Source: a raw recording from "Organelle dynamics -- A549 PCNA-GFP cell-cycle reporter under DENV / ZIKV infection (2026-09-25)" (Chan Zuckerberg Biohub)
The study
Live A549 human lung adenocarcinoma cells, with PCNA endogenously tagged with GFP, were left uninfected (well C2) or infected at MOI 5 with dengue (C3) or Zika virus (C4), 33 fields per condition. They were seeded at 70,000 cells per well and imaged in 3D on the mantis correlative label-free and light-sheet microscope.

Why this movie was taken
It is one dengue field (well C3) of a collection recording cell-cycle state and cell morphology during infection; it was not chosen for what it shows and may be uneventful. Left panel: PCNA-GFP in white, a reporter of S-phase DNA replication foci. Right panel: label-free phase of the same field, one plane. No channel reports which cells are infected. There are 91 frames, 30 min apart, from 3 to 48 h after infection; virus was added before filming began. Scale 0.227 µm per pixel. Fluorescence is a projection that may not span the cells' whole depth, reduced in size, shown at fixed contrast with gamma 0.55; the brightest parts can saturate. Bleaching, drift and focus are uncorrected. Fields of one well may overlap.

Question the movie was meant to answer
How do PCNA signal, cell division and cell shape behave over time in a dengue-exposed culture, and do they change?

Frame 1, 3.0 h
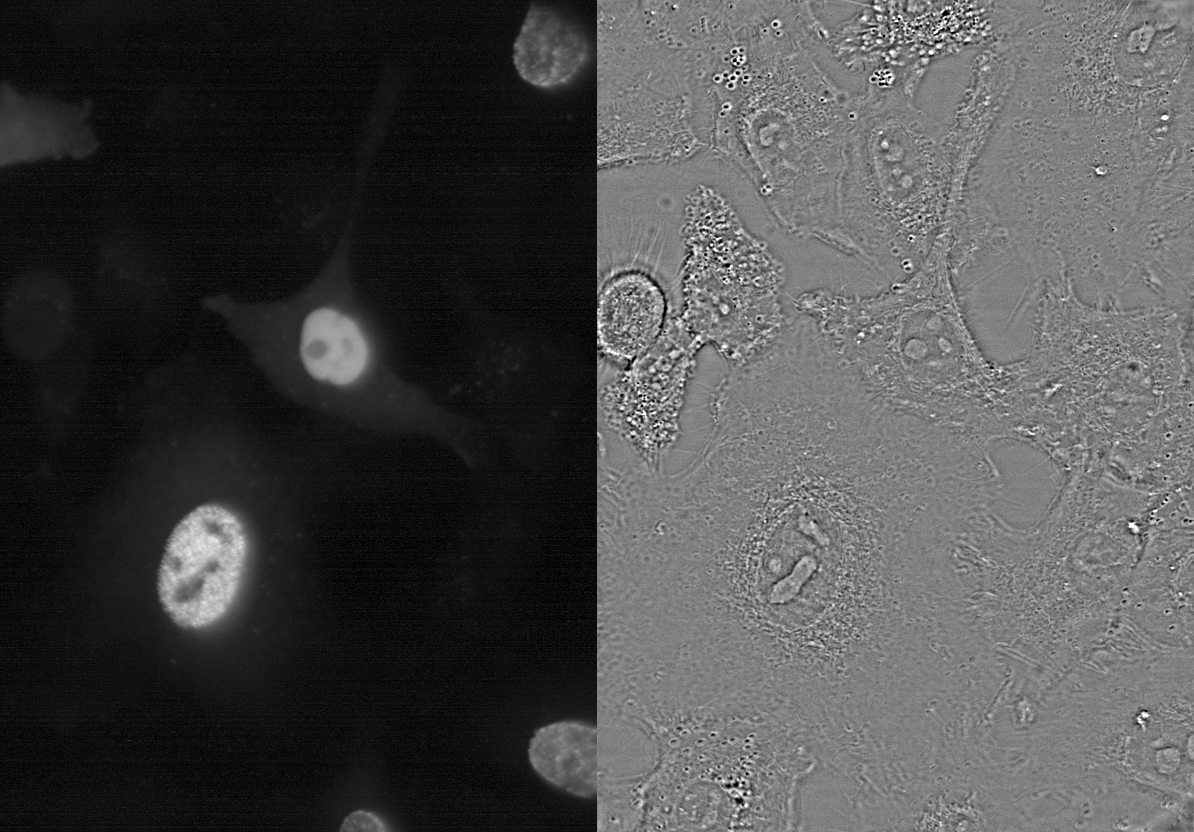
These are A549 lung carcinoma cells growing as a loose, flat sheet, with PCNA reporting their replication state. PCNA is the ring-shaped clamp that tethers DNA polymerases to the template: it spreads evenly through the nucleus in G1 and G2, gathers into foci at replication sites in S phase, and disperses through the cell at mitosis. Dengue, in contrast, copies its RNA in the cytoplasm on remodelled ER membranes. At 3 h, other work would place it around entry and early translation, so this frame is close to a baseline, and no cell here can be called infected.

The culture is asynchronous. The large, very flat cell is replicating its DNA: fine PCNA foci fill its nucleus and spare the nucleoli, a pattern typical of early to mid S phase. Its spindly neighbour has smooth nuclear PCNA and some in the cytoplasm, so it is probably in G1 or G2. Nuclei at the field edges also look textured, suggesting S phase. Many cells with clear nuclei and nucleoli in phase show almost no PCNA, perhaps because they express little or lack the tag. One cell has rounded up, still anchored by retraction fibres; it could be entering mitosis or detaching, and later frames should decide.

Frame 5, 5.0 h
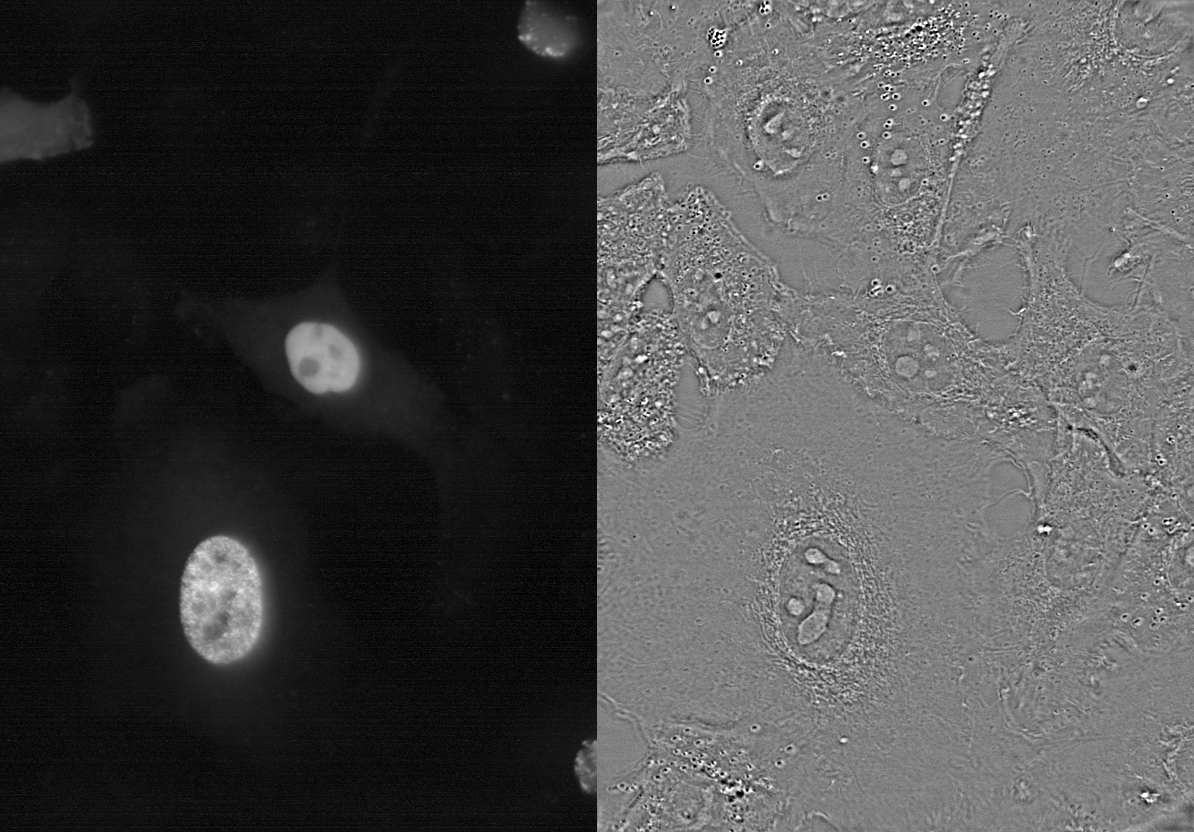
The replicating cells are moving through S phase on schedule, with no sign yet that dengue is interfering. In the large flat cell, PCNA shifts from an even, fine grain to an uneven pattern with brighter patches and faint rims around the nucleoli by 4.5–5 h. This fits a move toward mid S phase, when replication forks in other cells reach perinucleolar and peripheral heterochromatin. The nucleus at the upper edge is further along and is finishing: already coarse at 3 h, it carries separate, late-S foci at 4–4.5 h, and by 5 h its PCNA is mostly smooth with only a few foci left, chiefly at the rim. The nucleus leaving at the lower right edge also becomes more punctate.

The spindly cell keeps smooth nuclear PCNA, so it has not entered S phase; its long process thins as it broadens and extends elsewhere, ordinary migratory remodelling.

The rounded cell is gone by 3.5 h, with spread, granular cytoplasm in its place. It may have respread, divided or detached; no clear daughter pair settles which.

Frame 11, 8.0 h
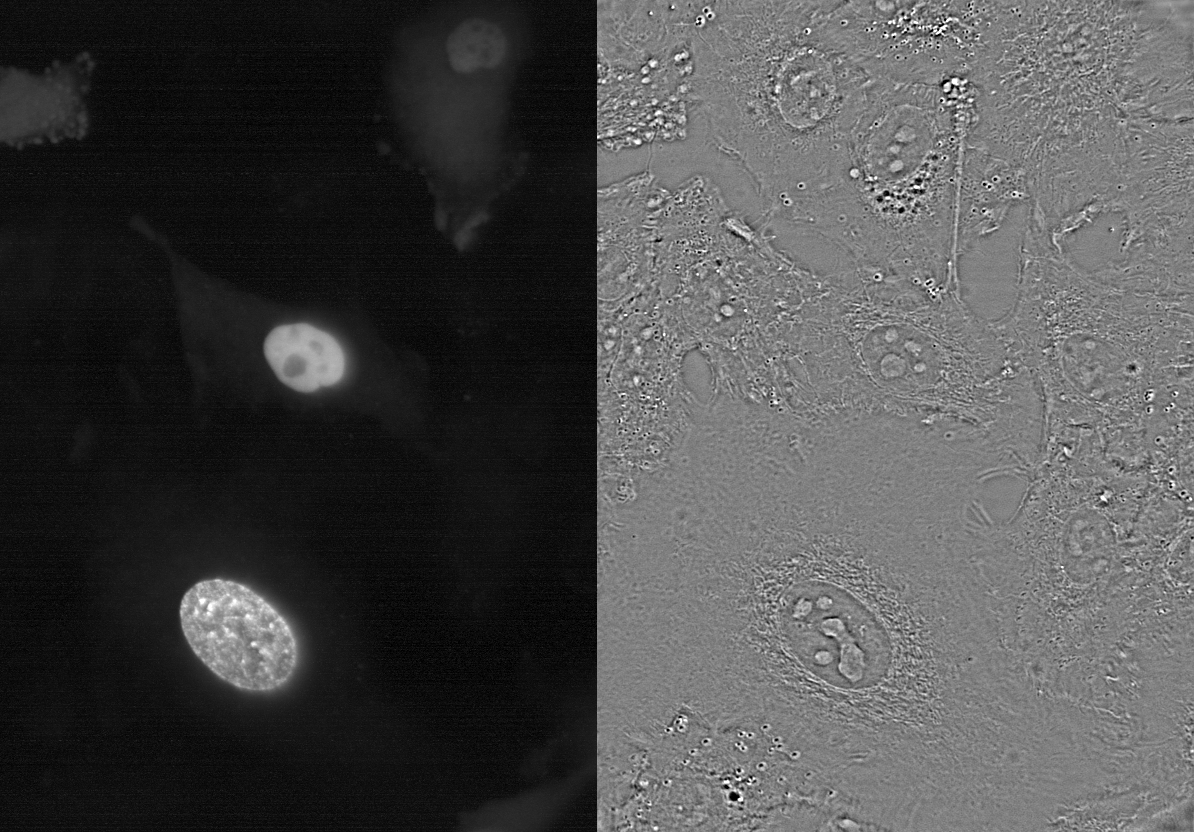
The large flat cell is advancing into mid S phase. Its PCNA stays patchy until about 6.5 h, then gathers by 7.5–8 h into larger, brighter foci near the nucleoli and a fine rim at the nuclear edge, as expected when forks reach perinucleolar and peripheral heterochromatin. Its nucleus and nucleoli turn together, probably driven by cytoskeletal forces. The spindly cell's PCNA remains smooth, so it has not begun replicating.

The upper-edge nucleus is smooth at 5.5 h, its S phase over, and then leaves the field. At the same edge a compact cell filled with diffuse PCNA stands at 7.5 h on long retraction fibres, and by 8 h it has spread to reveal a small, dim nucleus and much cytoplasmic PCNA. Rounding and respreading within an hour fit mitosis, perhaps of that same cell, although no division is visible. At the lower right edge the nucleus is still punctate at 6 h; a smooth nucleus holds the same place from 6.5 h, probably the same one after completing replication.

A neighbour clusters dark granules, probably lipid droplets or lysosomes, beside its nucleus. Inward transport would do this; without an infection marker, it cannot be attributed to dengue.

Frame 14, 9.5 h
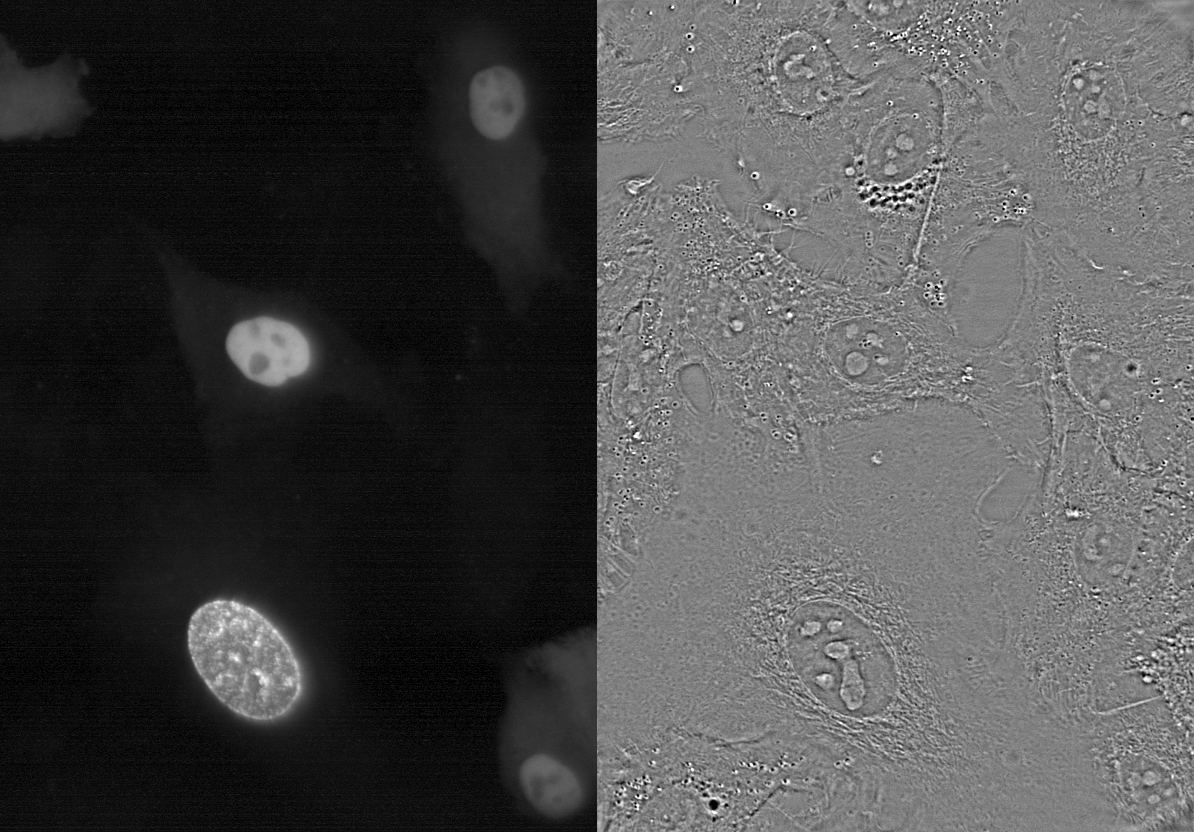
The large flat cell is still in mid S phase and appears to be moving from one set of replication sites to the next. Its coarse PCNA clusters persist through 9 h, then break into smaller patches by 9.5 h, while the nuclear rim sharpens and arcs outline the nucleoli. This probably reflects early clusters finishing as forks engage perinuclear and perinucleolar heterochromatin. Late S, with a few large, isolated foci, has not arrived.

The upper cell's nucleus brightens, mostly by 9 h, and enlarges from about 130 to 165 µm² by 9.5 h, while its cytoplasmic PCNA thins. Rebuilding of the nuclear pool by import during early G1 would do this, which modestly strengthens the post-mitotic reading, although flattening into better focus could contribute. At the lower corner two PCNA-filled cells meet at 8.5 h: one has a dim nucleus and abundant cytoplasmic PCNA, the other is thick and held by retraction fibres and spreads over its neighbour by 9.5 h. They could be sisters, but their origin is unseen.

The spindly cell's nucleus shifts but stays smooth, so replication has not begun. The neighbour's granules remain packed beside its nucleus. Nothing here points specifically to dengue.

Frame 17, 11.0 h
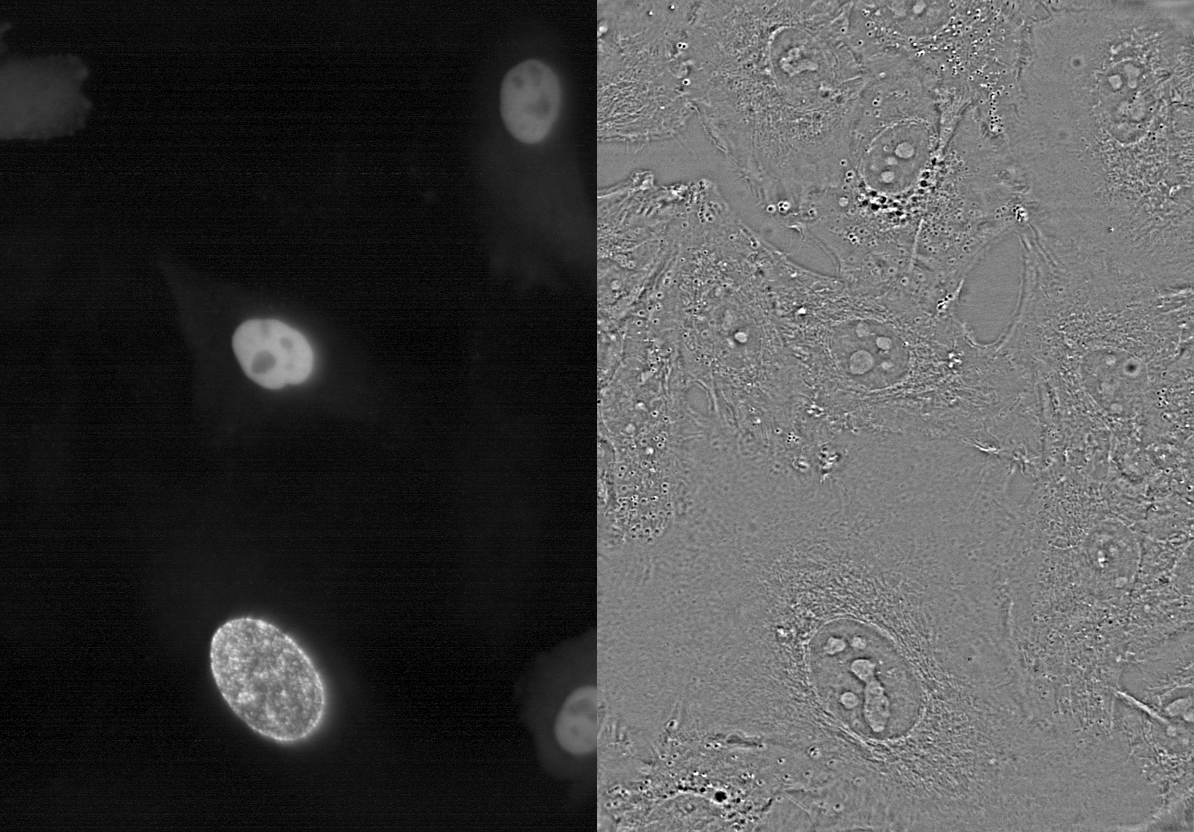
The large flat cell is still replicating its DNA, and its active sites have redistributed. The coarse interior PCNA clusters break up by 10 h into finer, denser patches, while the bright rim at the nuclear edge persists to 11 h. This fits clusters of forks finishing in the interior while others work through peripheral heterochromatin. It has now been in S phase for at least 8 h, not unusual for cultured human cells, so the duration alone does not suggest a viral block.

The upper and lower-corner cells follow parallel courses: their smooth nuclei brighten relative to the thinning cytoplasm, and the upper nucleus also enlarges to about 200 µm². Continued nuclear import in early G1 could explain both, as could spreading; neither shows replication foci. The spindly cell also remains smooth.

The neighbour's crescent of granules stays beside its nucleus, at most slightly looser by 11 h. Small gaps in the sheet close as cells spread. No division or dengue-specific damage is visible.

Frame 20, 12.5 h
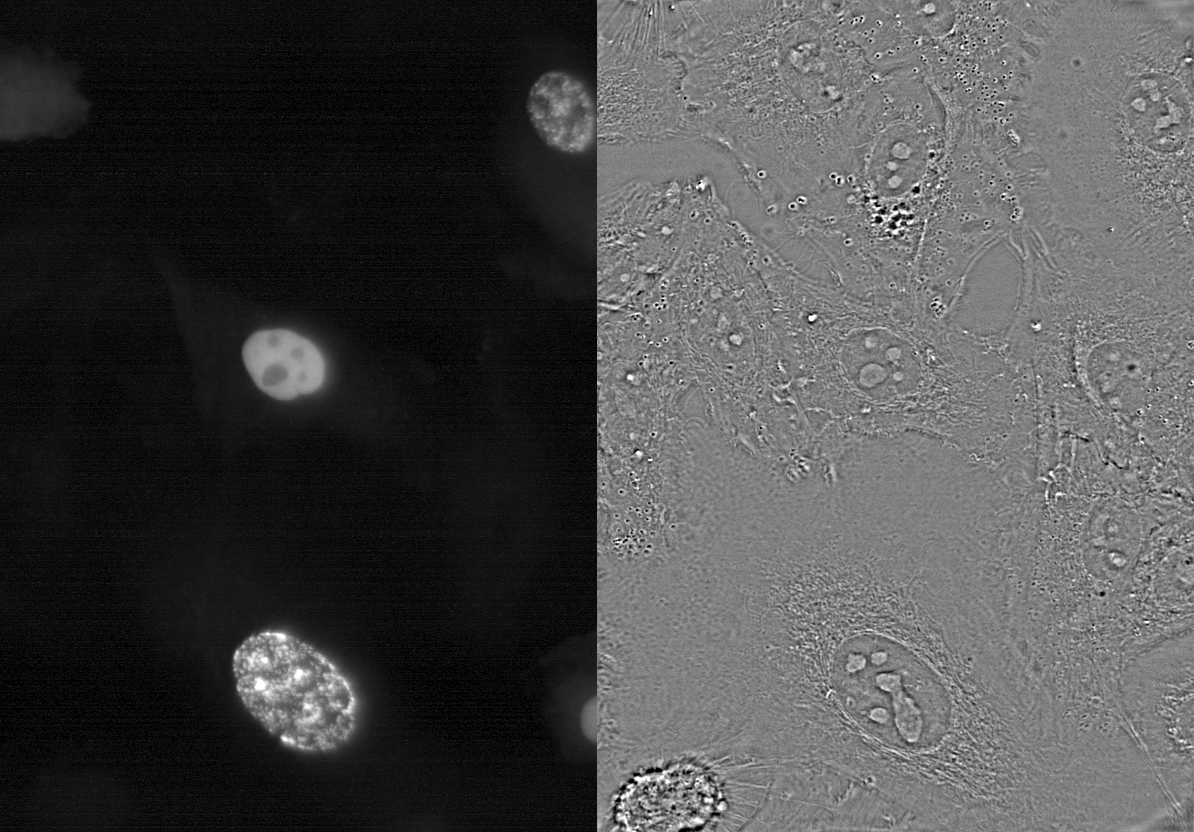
The upper cell has begun replicating its DNA. Its nuclear PCNA is smooth through 11 h and faintly speckled at 11.5 h, then condenses into foci by 12 h, as clamps load at active forks, and the foci stand out more by 12.5 h. If this cell had divided around 7.5 h, G1 lasted under about 5 h, which is short, so the earlier post-mitotic reading is weakened; it may have been in later G1.

The large flat cell is probably moving from mid toward late S phase. One bright interior focus stands out by 12 h and several by 12.5 h, while the perinuclear rim breaks into patches, consistent with forks concentrating in late-replicating heterochromatin.

The spindly cell's PCNA stays smooth. A granular, PCNA-dim cell at the lower edge rounds up between 12 and 12.5 h, leaving radial retraction fibres; mitotic entry, or detachment and death, would both fit. The neighbour's granules stay clumped beside its nucleus. Nothing here identifies dengue as a cause.

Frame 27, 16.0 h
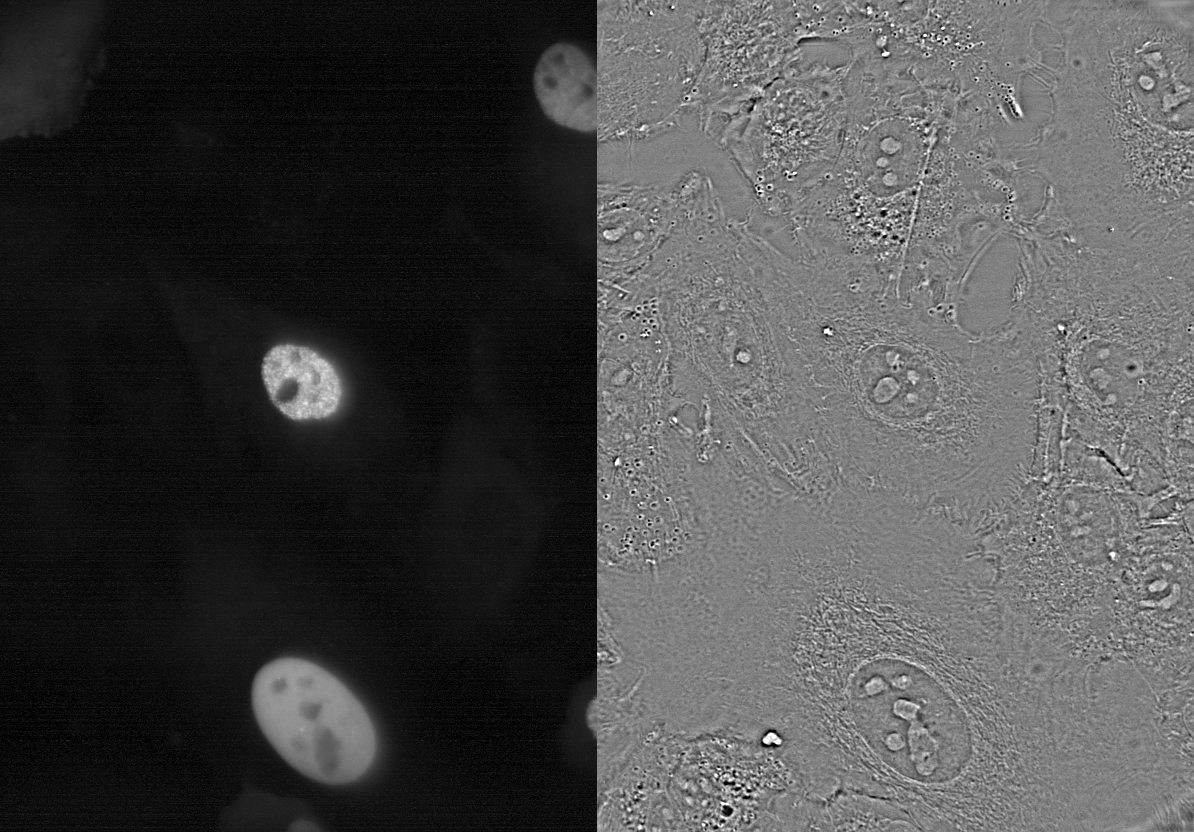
The large flat cell finishes replicating its DNA and passes into G2. Its PCNA gathers by 13.5 h into separate, bright foci across the nucleus, the largest at its rim and around nucleoli, the late-S pattern; half an hour later only a few points remain. The nucleus is smooth by 15–16 h, as clamps unload from completed DNA. Its S phase lasted at least about 10.5 h.

The spindly cell enters S phase, so its long smooth state was G1, not G2. Faint grain at 13 h becomes strong foci by 13.5 h, then finer, denser texture by 16 h, as does the upper cell's. Many origins firing, first in clusters and then more widely, could explain this.

PCNA-dim cells are dividing. One at the top rounds up at 15.5 h on retraction fibres, and by 16 h two adjacent granular cells lie in its place, almost certainly its daughters. Another rounds at the right edge at 13.5 h and is replaced by spread cytoplasm, probably also mitosis. The lower-edge rounded cell has flattened by 13 h, making death unlikely. These cells still cross G1/S, complete S and divide, but their infection status is unknown.

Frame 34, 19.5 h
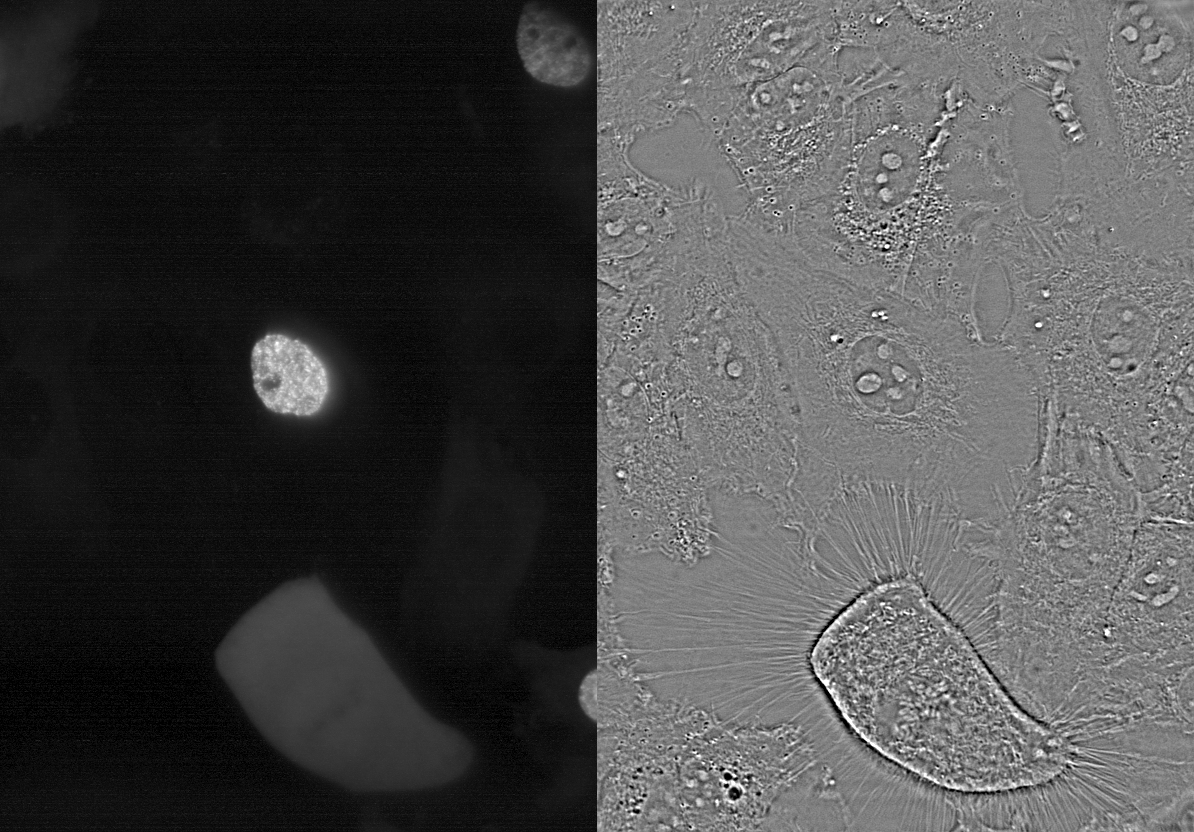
The large flat cell leaves G2 and enters mitosis. Its PCNA stays smooth and nuclear through 18.5 h while the nucleus turns. By 19 h the nucleus is rounder and its nucleoli are breaking into streaks, as expected when chromatin condenses and nucleolar transcription stops in prophase. By 19.5 h PCNA fills the whole cell, so the nuclear envelope has broken down within that half hour. The body has contracted and thickened, leaving radial retraction fibres that hold its former footprint and can guide respreading. A faint dark streak in the PCNA may be condensed chromosomes excluding it. Death could also round a cell, but this sequence favours mitosis. G2 lasted roughly 4–5 h, with no obvious arrest.

The spindly cell remains in S phase, with dense foci throughout its nucleus. The upper cell's PCNA becomes patchier from 18 h, probably mid S. The nucleus at the lower right edge is also textured, supporting S phase there. Infection status remains unknown.

